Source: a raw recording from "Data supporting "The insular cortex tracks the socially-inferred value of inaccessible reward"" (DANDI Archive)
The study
Male mice learned that a cue predicts a chocolate milkshake. On separate days the cue came with the reward out of their reach while three, one or no other mice could get it. Each session was followed by innocuous and painful stimuli. The authors ask how the insula represents a reward only others can reach, and whether exclusion changes responses to pain.

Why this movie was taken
It is one of many such recordings, not chosen for its content and possibly uneventful. It shows the touch and pain test after a one-mouse exclusion session, in awake wild-type C57BL/6J male Cage20-M2 (intermediate rank). A head-mounted one-photon miniscope images anterior insular cortex through a GRIN lens; GCaMP7f brightens when neurons are active. Left: fluorescence. Right: dF/F of the same field against each pixel's 25th percentile in the clip, black -1.5% to white +16.4%. The clip covers 0-59.7 s, from 13.2 min into a 23 min recording: 200 frames, about 0.3 s apart, each averaging 3 raw frames. Pinprick is logged at 14.8 s (may be approximate). The stored movie was motion-corrected, 8-bit and apparently spatially filtered: dF/F is only relative and dark halos may be artefacts. Bleaching was not corrected. No spatial scale; orientation uncertain.

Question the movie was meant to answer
Does activity in the imaged field change around the pinprick, and if so where, when and in which direction, compared with activity at other times?

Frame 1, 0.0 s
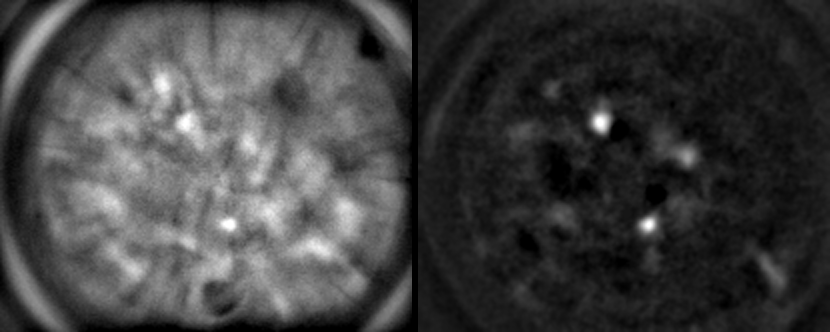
The anterior insular cortex of an awake mouse is sparsely active here, about 15 s before the logged pinprick. Two compact, probably soma-sized sources carry strong GCaMP7f signal well above their own baselines. A third to their side is moderately raised, an elongated source near the edge of the lens view is weaker, and most of the field sits near baseline. Because GCaMP7f follows calcium entering during spiking and decays over hundreds of milliseconds or longer, these cells probably fired within the last second or so, unprompted by the needle.

Anterior insula is known from other work to combine bodily, taste and pain signals with motivational and social context, through excitatory neurons restrained by local interneurons. This view cannot separate those types, and one-photon light mixes in out-of-focus cells and neuropil, so the broad patches in the raw fluorescence are not necessarily active neurons; the dark streaks are probably vessels.

The pinprick will drive nociceptors whose signals reach insula through spinal cord and thalamus. It could recruit new cells, suppress active ones or change little. Since cells are already active, a response must stand out from this ongoing firing. The dark spots beside active cells may be filtering artefacts, so they are weak evidence of inhibition.

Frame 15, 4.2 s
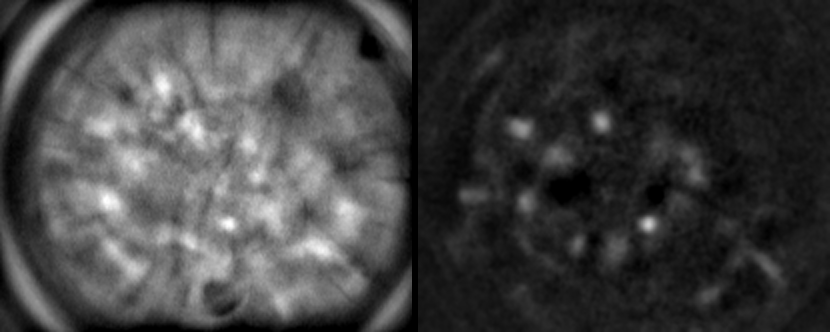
A second group of insular neurons becomes active together while the first group winds down, about 10 s before the logged pinprick. Between 2.7 and 3.6 s, at least four soft-edged sources rise within about a second on the side of the field that had been quiet. By 4.2 s another soma-sized source beside them is clearly active, and the raw fluorescence brightens there too. Such near-synchrony suggests shared input, perhaps from movement, arousal or the experimenter's approach, though a small focus shift could contribute.

One of the two initially bright cells dims from the start, whereas the other holds its peak for about 1.5 s before it too declines. GCaMP7f should have decayed sooner after a single burst (half-decay about 0.3 s in another preparation, PMC10060165), so both probably kept firing, at rates that fell at different times. The dark patch amid the newly active cells deepens as they rise, which fits a filtering artefact at least as well as inhibition. Any pinprick response must therefore exceed spontaneous group events like this one.

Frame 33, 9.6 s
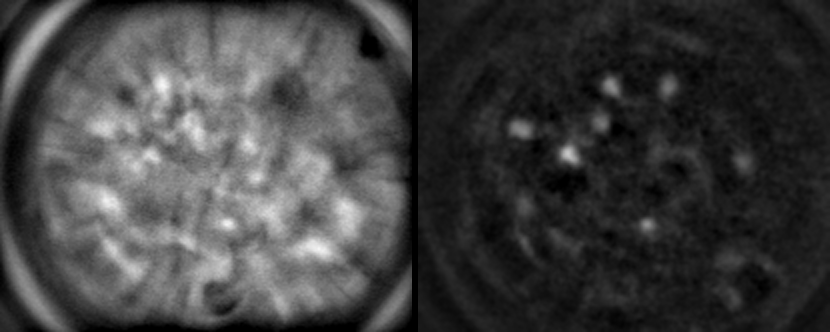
Insular activity is turning over from cell to cell before the logged pinprick, rather than building into one population response. Several soft-edged sources seen at 4.2 s fade over the next 2-3 s, whereas a compact neighbour stays active throughout and the persistent cell on the opposite side keeps dimming. Two other soma-sized sources emerge gradually between about 5 and 7 s, and a third flickers up nearby. Between 8.7 and 9.6 s that third source strengthens and a weakly raised spot becomes the field's strongest signal, also visible in raw fluorescence. This abrupt local onset probably reflects a burst of spikes; the slower rises suggest sustained firing or blurred, deeper sources.

The dark patch beside the bursting cell becomes less dark as that cell brightens, so my simple filtering explanation is weakened there. Local activity or focus may contribute, but recovery from inhibition cannot be established. With the needle still about 5 s away, strong single-cell transients also belong to the baseline.

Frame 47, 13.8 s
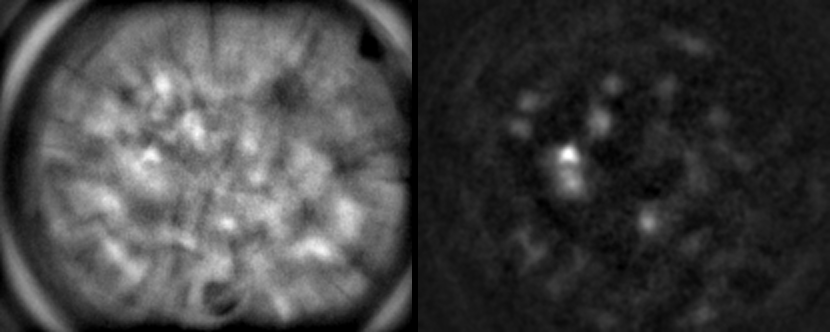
Insular firing first concentrates in a small cluster and then, from about 12.5 s, begins to recruit more cells, 2 s before the logged pinprick. The cell with the abrupt onset brightens further by about 11 s and stays near the display ceiling through 13.8 s, so it probably fires for over 4 s. The formerly dark tissue beside it passes baseline by 10.2 s and glows diffusely by 11.1 s, perhaps from neuropil or deeper cells. Between 12.3 and 13.8 s a blurred, soma-sized source emerges there, also visible in raw fluorescence, and probably marks a second neuron becoming active.

Other rises overlap it. A weak source on the opposite side appears at about 12.6 s, one of the two cells that were bright at the start strengthens again by 13.2 s, and a cell beyond the cluster starts climbing at about 13 s. The share of the lens view above 4% dF/F, steady near 1.5% for most of the first 12.5 s, reaches 2.4% by 13.8 s. Meanwhile two cells farther off fade, as firing slows and calcium clears. A late log, touch or handling could link this recruitment to the needle, but spontaneous activity is equally possible.

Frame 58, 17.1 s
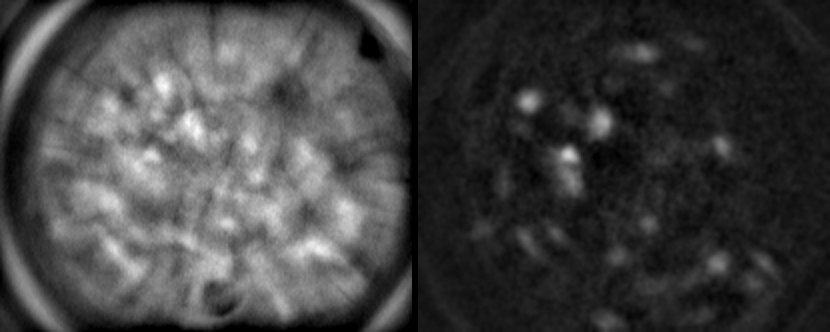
More insular cells become active around the logged pinprick, continuing a recruitment that had already begun rather than responding all at once. The cell beyond the cluster, climbing since about 13 s, strengthens until about 16 s, and a source on the opposite side steps up at 14.4 s. These early rises tie poorly to a needle at 14.8 s unless the log is late or touch came first. A source near the edge of the lens view emerges by 15.0 s, a group on the far side by 15.6-15.9 s, and the cluster's neighbour steps up between 15.9 and 16.5 s.

The cluster's two cells stay strong through about 15.9 s, then dim, and an isolated cell fades throughout, continuing from before the log. Rises nevertheless outweigh falls: the share of the view above 4% dF/F grows from about 2.5% at the log to 3.2% by 16-17 s, twice its level in the first 12 s. Pain, withdrawal or arousal could recruit the later cells, but growth that starts before the log cannot be assigned to the needle. The whole field barely shifts sideways, so lateral movement does not produce these rises, though a focus shift could still affect the blurred edge sources.

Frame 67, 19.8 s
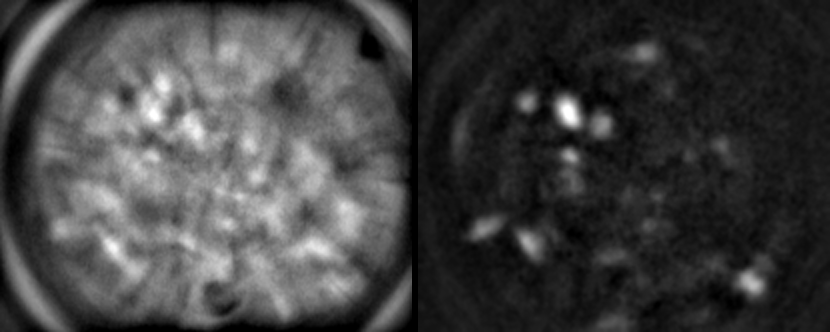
Several insular neurons rise strongly 2.5-5 s after the logged needle while earlier-active ones decline, which holds overall activity at a raised level. The clearest recruit lies between two already active cells: it emerges at about 17.1-17.4 s and climbs steadily to the display ceiling by 19.8 s, with matching brightening in raw fluorescence. GCaMP7f rises faster than this, so the cell probably fired at a sustained or growing rate rather than in one burst. Its flanking neighbours dim meanwhile, but calcium clearance after reduced firing explains that as well as local inhibition does.

An elongated source toward the edge rises within about a second, plateaus, then eases, while the one beside it strengthens gradually; off-axis lens blur may stretch both. On the far side, one source climbs steadily from about 16.5 s and is strong by 19.8 s as its neighbour fades. From about 18 s the share of the view above 4% dF/F levels off near 3.8%, some 2.5 times its level in the first 12 s. Lingering pain, arousal or paw-directed behaviour could sustain this, yet the staggered onsets, and the start of the rise before the log, do not single out the needle.

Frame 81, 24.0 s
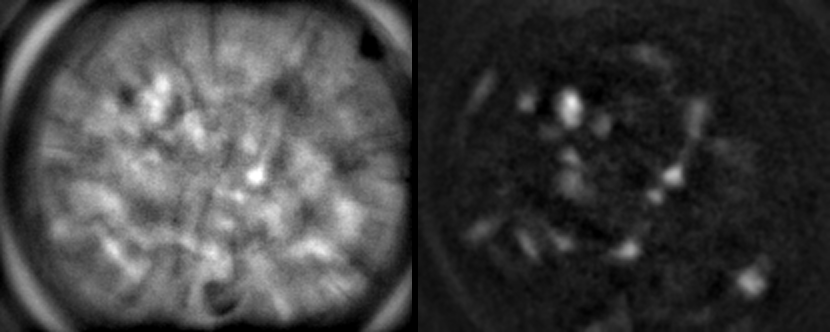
One insular neuron near the middle of the field becomes strongly active about 8.5-9 s after the logged pinprick. Its compact, angular soma stands out by 23.4 s and brightens by 24.0 s, also in raw fluorescence, with a thin process linking it to a blurred patch farther off. This resembles a pyramidal cell with an apical dendrite filling with calcium, although a shifting vessel edge or separate overlapping cells could create the apparent link. The patch is already raised while the soma is still strengthening, but that order cannot establish that dendritic activity came first.

A smaller source beside it, weakly active from 21.9 s, sharpens as well, and another nearby rises unevenly, so shared input is possible. The late recruit from the last note stays near the display ceiling until about 21 s, then loses roughly a third of its signal by 24.0 s; its flanking neighbours and the edge cells fade. Such a delay fits ongoing turnover, or later behaviour or arousal, better than an immediate pain-evoked volley.

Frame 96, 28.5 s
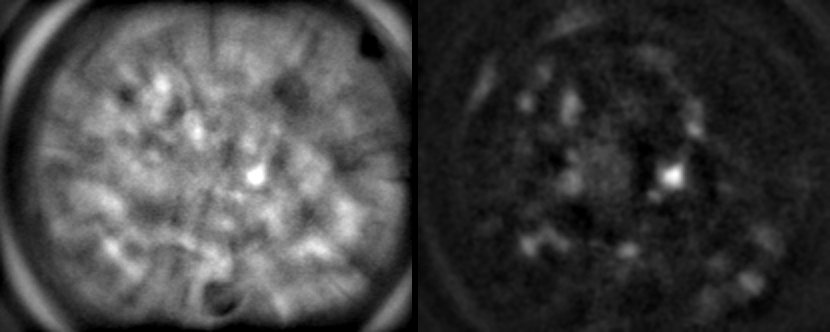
Several insular cells peak together about 10 s after the logged pinprick, and activity then narrows onto one dominant neuron. Around 24.9-25.5 s the angular soma nears the display ceiling as its smaller companion, a compact source farther along and two sources in the older cluster's sector all reach local peaks. These rises are much larger than the small sideways shift of the field could produce, so shared input is plausible. The angular soma then stays bright through 28.5 s, also in raw fluorescence, so it probably kept firing for seconds. Its companion and the compact source lose a third to a half of their signal, so any shared input did not hold all cells equally.

The thin process and far patch weaken while the soma brightens, and by 28.5 s a compact spot stands out at the patch's near end. This weakens my apical-dendrite reading: faster dendritic calcium clearance could explain the fading, but a separate cell or vessel edge fits too.

Elsewhere, the earlier late recruit keeps dimming and weak sources appear near the far edge. A diffuse central glow at 28.5 s may reflect neuropil or a focus shift. The staggered declines suggest ongoing turnover more than a lasting population response to pain.

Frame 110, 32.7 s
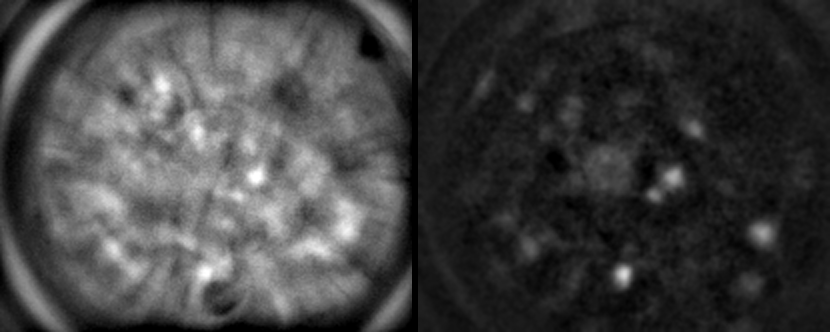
Insular firing passes from the dominant neuron to several others 14-18 s after the logged pinprick. The angular soma dims gradually, as its firing slows and calcium clears, while its small companion stays weak until about 31 s and then brightens clearly by 32.1 s. Their opposite trends make them more likely two separately driven cells than one cell and its blur. The compact spot at the end of the former process persists as the soma fades, further weakening my dendrite reading.

A cell on the opposite side doubles its signal in about 0.6 s, peaks at 29.4 s and then declines over several seconds, as expected of a burst followed by slowing firing. A new soma-sized source emerges at about 29 s and climbs to near the display ceiling by 32.7 s, with matching raw brightening, so it probably fires for seconds; its neighbour fades meanwhile. Another cell toward the lens edge rises mainly after 31 s. The faint central glow wanes and returns, perhaps from neuropil or focus. Overall the share of the view above 4% dF/F falls back to about 1.8%, near its level before the needle. These staggered onsets still favour ongoing turnover over a delayed pain response.

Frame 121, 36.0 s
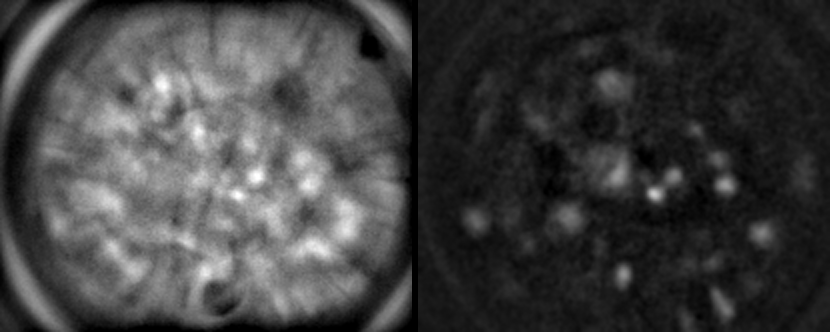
Insular neurons across much of the field become active within about two seconds, roughly 20 s after the logged pinprick. This looks more like a loosely coordinated group event than the one-by-one handover of recent notes. The small companion cell weakens until about 34.2 s, then climbs past the still-dimming angular soma, which further supports two separately driven cells. A soma-sized source farther along appears at 34.8 s and strengthens, also in raw fluorescence, and its neighbour follows. Blurred sources on the far side and beyond the central glow rise by 35.4 s and strengthen by 36.0 s. The share of the view above 4% dF/F doubles, from about 1.5% to 3.2%.

Within the glow, a compact source now stands out, probably a neuron firing amid neuropil or out-of-focus cells. Elsewhere, the cell near the ceiling at 32.7 s fades.

Shared input from movement, arousal or another touch could explain the rise. The field barely shifts sideways, so displaced tissue does not produce it, although a focus change could affect the elongated edge sources that appear early. The 20 s delay argues against a direct pinprick response, and this rise is as large as the one around the needle.

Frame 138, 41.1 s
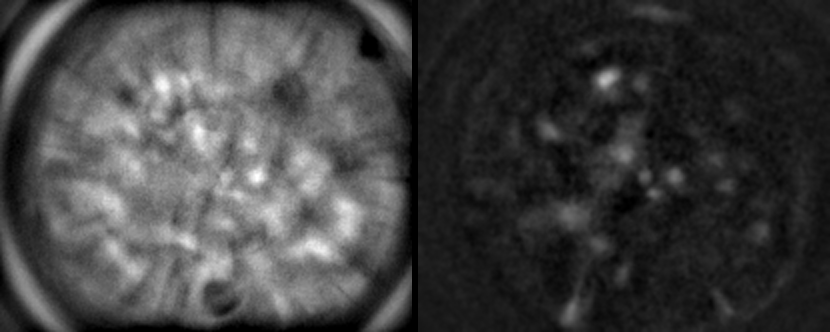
The loosely coordinated insular event breaks up 21-26 s after the logged pinprick, its cells quieting at different rates while a few strengthen. The small companion and the active sources on its far side dim over several seconds, consistent with slowing firing and calcium clearance. A third small cell beside the companion appears by 36.9 s and holds for about 3 s before fading. The angular soma dims too, then recovers slightly at 41.1 s as the companion keeps falling, again supporting separate drive.

Farther off, a compact source brightens steadily within one blurred patch as the rest of that patch fades, suggesting a sustained neuron overlapping a deeper or out-of-focus one. Another cell emerges by 37.8 s and persists, whereas a nearby source rises and fades within about 3 s. The compact source in the central glow blends away by 37.8 s; a different one stands out by 41.1 s as the glow shrinks.

An edge streak and arcs from about 40 s suggest tissue shift, making those late changes less certain. No shared time course points to pain.

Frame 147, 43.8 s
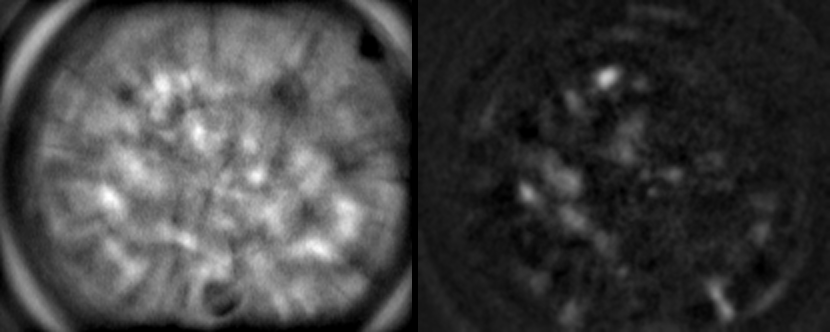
Insular activity shifts to a group of neighbouring sources on one side of the field 26-29 s after the logged pinprick, while the small cells around the companion quiet. A blurred source beside an already raised patch peaks by 41.7-42.0 s and fades through 43.8 s. As it fades, a narrower source about one soma width away rises from 42.9 s and is strong by 43.8 s. The brightest point slides between them, but the field as a whole hardly moves, so two overlapping cells handing over are likelier than one neuron firing twice or one source displaced. Beside it, a broader source emerges from 42.6 s and strengthens to 43.8 s, with matching raw brightening, so shared drive is plausible.

The compact cell in the far patch stays strong, probably through continued firing, as the source in the central glow loses contrast. A nearby cell fades while another appears between it and that strong cell.

At the edge, one elongated source weakens as another brightens sharply, and arcs and dark spots appear. Sideways movement is too small to create the group's rise, although a slight focus shift could change its contrast. The delay and gradual handover leave little to tie it to pain.

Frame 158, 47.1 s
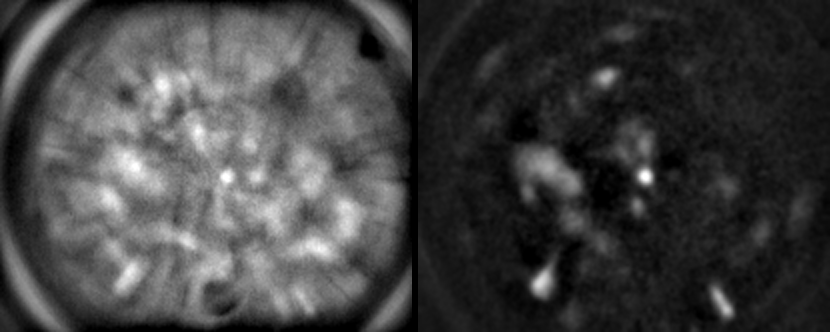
Three insular neurons switch on one after another 29-32 s after the logged pinprick, while the side group stays active with its balance shifting. A source near the lens edge is faint at 43.8 s, strengthens from 44.4 s and brightens through 46.5 s, also in raw fluorescence. Its teardrop shape suggests a soma with a proximal dendrite filling with calcium, but it points almost exactly toward the field centre, as off-axis lens blur would.

Near the middle, two compact cells separate in time: one appears by 45.0 s, peaks around 45.6-45.9 s and fades, while its neighbour emerges by 45.3-45.6 s and climbs to the display ceiling by 47.1 s. The neighbour lies where the third small cell appeared beside the companion at 36.9 s, so it is probably that neuron firing again, now much more strongly. The first cell probably fired a brief burst and the second sustained or accelerating firing. Shared input with different responses is possible.

In the side group, the broad patch strengthens as its narrow neighbour dims, so they are driven separately. This strong, staggered recruitment, larger overall than that around the needle, further favours ongoing turnover over a pain response.

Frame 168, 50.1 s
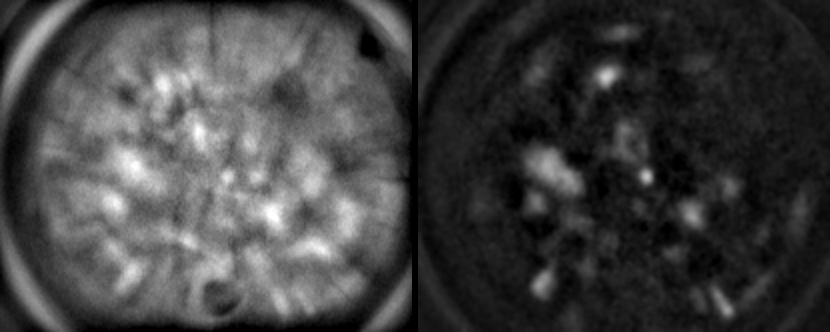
Insular firing passes to a new source while the cells that led the last sequence quiet, 32-35 s after the logged pinprick. The middle cell dims steadily after about 47.7 s, and its small neighbour nearly fades out, as firing slows and calcium clears. A soma-sized source farther off emerges by 48.6 s, is strong by 49.2 s and stays so, with matching raw brightening. GCaMP7f rises quickly at burst onset, so this source probably fired a burst and kept firing. The source next to it also rises by 49.2 s but eases by 50.1 s, so any shared drive was brief.

The teardrop source loses its tail as its body dims, which fits a clearing dendrite or blur falling below contrast. The far compact cell strengthens, and the side group dips, then recovers. The central glow looks ring-like, but is much broader than the compact cells, so defocus or several sources seem likelier than one soma with a dark nucleus. Onsets and declines remain unsynchronised, as before the needle.

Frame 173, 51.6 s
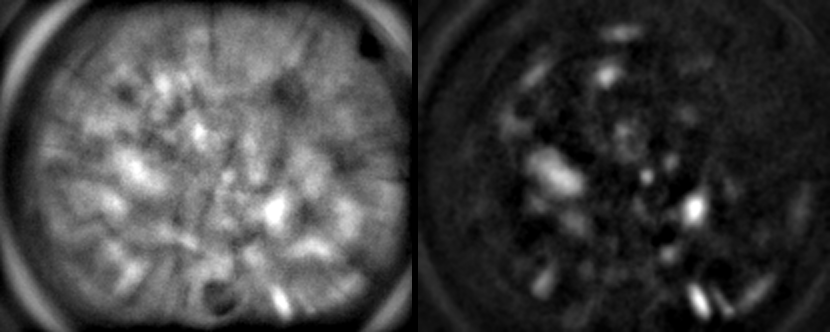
Two insular sources drive the strongest rise, 35-37 s after the logged pinprick. The soma-sized source that took over in the last interval steps up from 50.4 s and reaches the display ceiling by 51.3 s, also in raw fluorescence. Its brightest point moves by about half a soma width within 0.3 s while the rest of the field stays in place, so a second, overlapping cell probably joins and fires the strong, accelerating burst.

Near the lens edge, an elongated source appears by 50.4 s and brightens strongly while the parallel one beside it dims. Both are visible together in separate places, which fits two sources better than one sliding sideways. Edge sources on the opposite side also strengthen from about 51 s; sideways movement is far too small to produce these rises, though a focus change could reshape them.

Two small neurons near the dominant one emerge or strengthen by 51.3-51.6 s, perhaps through shared input, as the middle cell and the teardrop source fade. The side group's broad patch strengthens. This late, mixed recruitment adds to a rise in overall activity that already exceeds the one around the needle.

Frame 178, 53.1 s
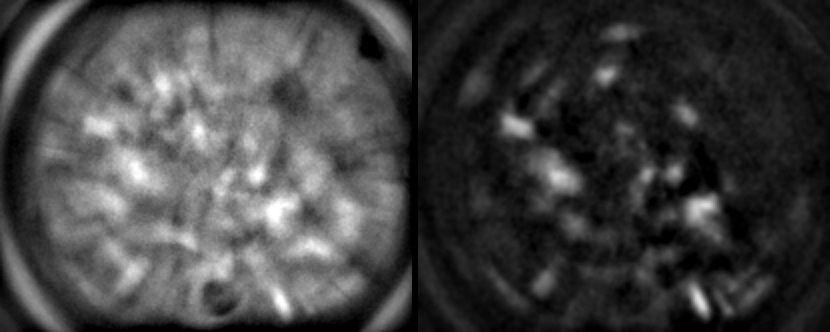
Insular activity spreads from the dominant source to several others 37-38 s after the logged pinprick. A compact source near the lens edge on the opposite side, weak at 51.6 s, rises from about 51.9 s and is strong by 52.8 s, with matching raw brightening. A separate cell beyond the central glow climbs over the same second, and one of the two small neurons near the dominant source brightens from about 52 s. Their overlapping rises fit shared input better than one-by-one handover.

The dominant source loses its sharp peak as a neighbouring point, about half a soma width outward, brightens past it by 53.1 s, so another cell is probably joining while the first slows. The field as a whole shifts by only a few percent of a soma's width. That could change these signals by about 1% dF/F or less, against rises of about 5-8%, so sideways tissue movement does not explain the spread; a focus change remains possible. A dark band deepens beside the dominant source, but filtering could produce it, so it is poor evidence of inhibition. The side group's broad patch dims modestly and narrows. Another loosely coordinated event this late is weak evidence for pain.

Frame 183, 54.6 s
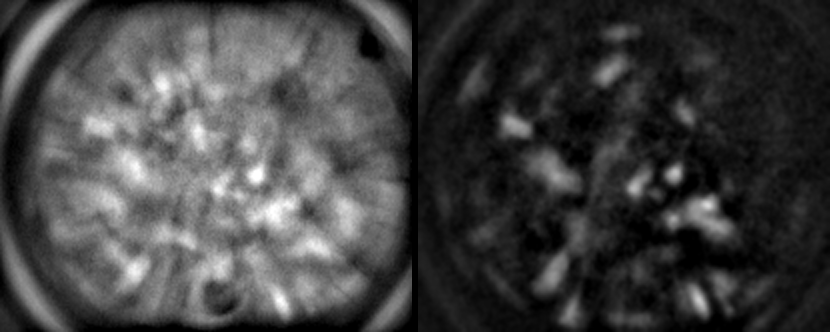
Insular firing moves from the dominant source to the small neurons around it 38-40 s after the logged pinprick. One of them brightens by 53.7-54.0 s and holds; it lies where the angular soma fired at 24-28 s, so it is probably that neuron active again. In another small source, the end belonging to the cell that reached the ceiling near 47 s fades while the opposite end, about a soma width away, strengthens at 54.0-54.3 s. Both rises are matched in raw fluorescence, and the second probably marks an overlapping neighbour taking over. A compact source on the dominant source's inner side also climbs steadily. These staggered rises fit local excitation or shared input reaching cells with different thresholds.

The dominant source dims and resolves into a small peak with an outward extension, supporting overlapping neighbours more than simple spread from one cell. The broad patch across the field fades gradually, as slowing firing and calcium clearance would produce.

A faint band crosses the central field toward the lens edge from about 54.0 s, and elongated sources strengthen near its end. Its length suggests a vessel or focus shift, or diffuse neuropil, rather than one neuron. Nothing here points to pain.

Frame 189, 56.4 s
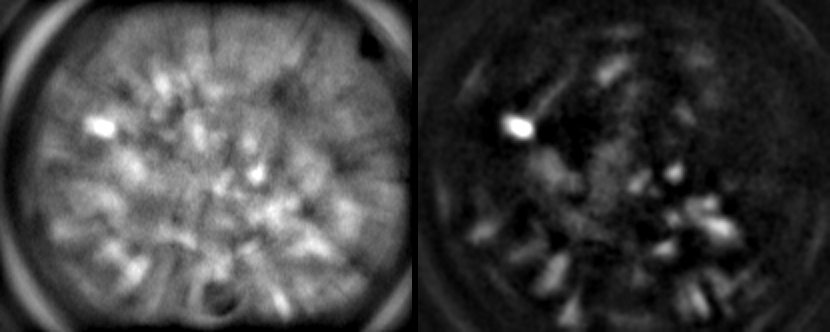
One insular neuron fires strongly 40-42 s after the logged pinprick, and a faint line beside its soma brightens too. The signal rises from about 55.2 s and reaches the display ceiling by 55.8 s, also in raw fluorescence, so the cell probably fired a sustained or accelerating burst. Its peak lies where a compact neuron was active at 4-12 s, probably the same cell, and about half a soma width from the moderately active source of the last few seconds, so two cells may overlap here.

The thin, straight line was already present as the source first rose near 52.5 s, faded by 54.3 s, and returns with the burst. A dendrite filling with calcium could do this. However, the line runs across the lens radius, parallel to other elongated sources in this sector, as off-axis astigmatism (strong in GRIN lenses, PMC10838304) would draw any small or out-of-focus source. The dendrite reading is therefore weak.

Around the former dominant source, activity moves to its outward extension, further supporting an overlapping neighbour, while a small separate source nearby brightens steadily. The central band loses its continuous edge-directed course by 56.4 s, which favours diffuse signal or shifting focus over one neuron. This late, cell-specific burst adds no evidence for pain.

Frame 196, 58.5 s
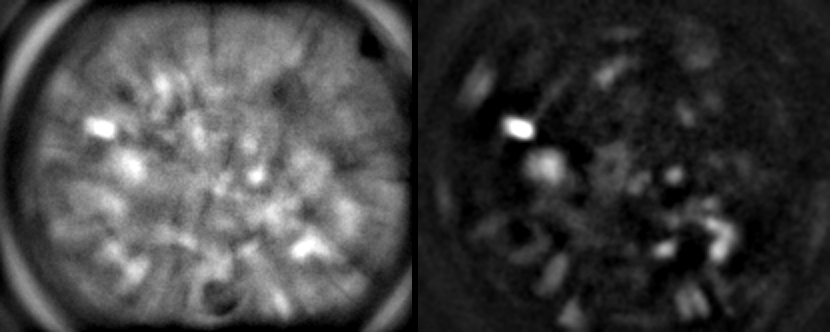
The strongly firing insular neuron stays at the display ceiling while a neighbour joins it, 42-44 s after the logged pinprick. The first soma holds its signal for over 2 s, so it probably kept firing, yet the straight line beside it fades, mostly after 57.0 s. Faster dendritic calcium clearance could separate the two, but a different, astigmatically stretched source or a focus shift fits as well, so a dendrite is not established. Beside the soma, a diffuse patch gathers into a rounded, soma-sized source from about 57.0 s, also brighter in raw fluorescence, suggesting a neuron becoming active amid blurred signal.

Around the former dominant source, a distinct spot more than a soma width beyond the extension's earlier peak rises from about 56.7 s, bending the group into a crescent. This suggests another, partly overlapping cell. The dark centre may be a filtering artefact. Two compact central neurons dim gradually. An edge source strengthens and a ring-like pattern appears across the field by 58.5 s; the field barely shifts sideways, so focus or diffuse signal is a likelier cause of the ring than displacement. The turnover remains unsynchronised, with no link to pain.

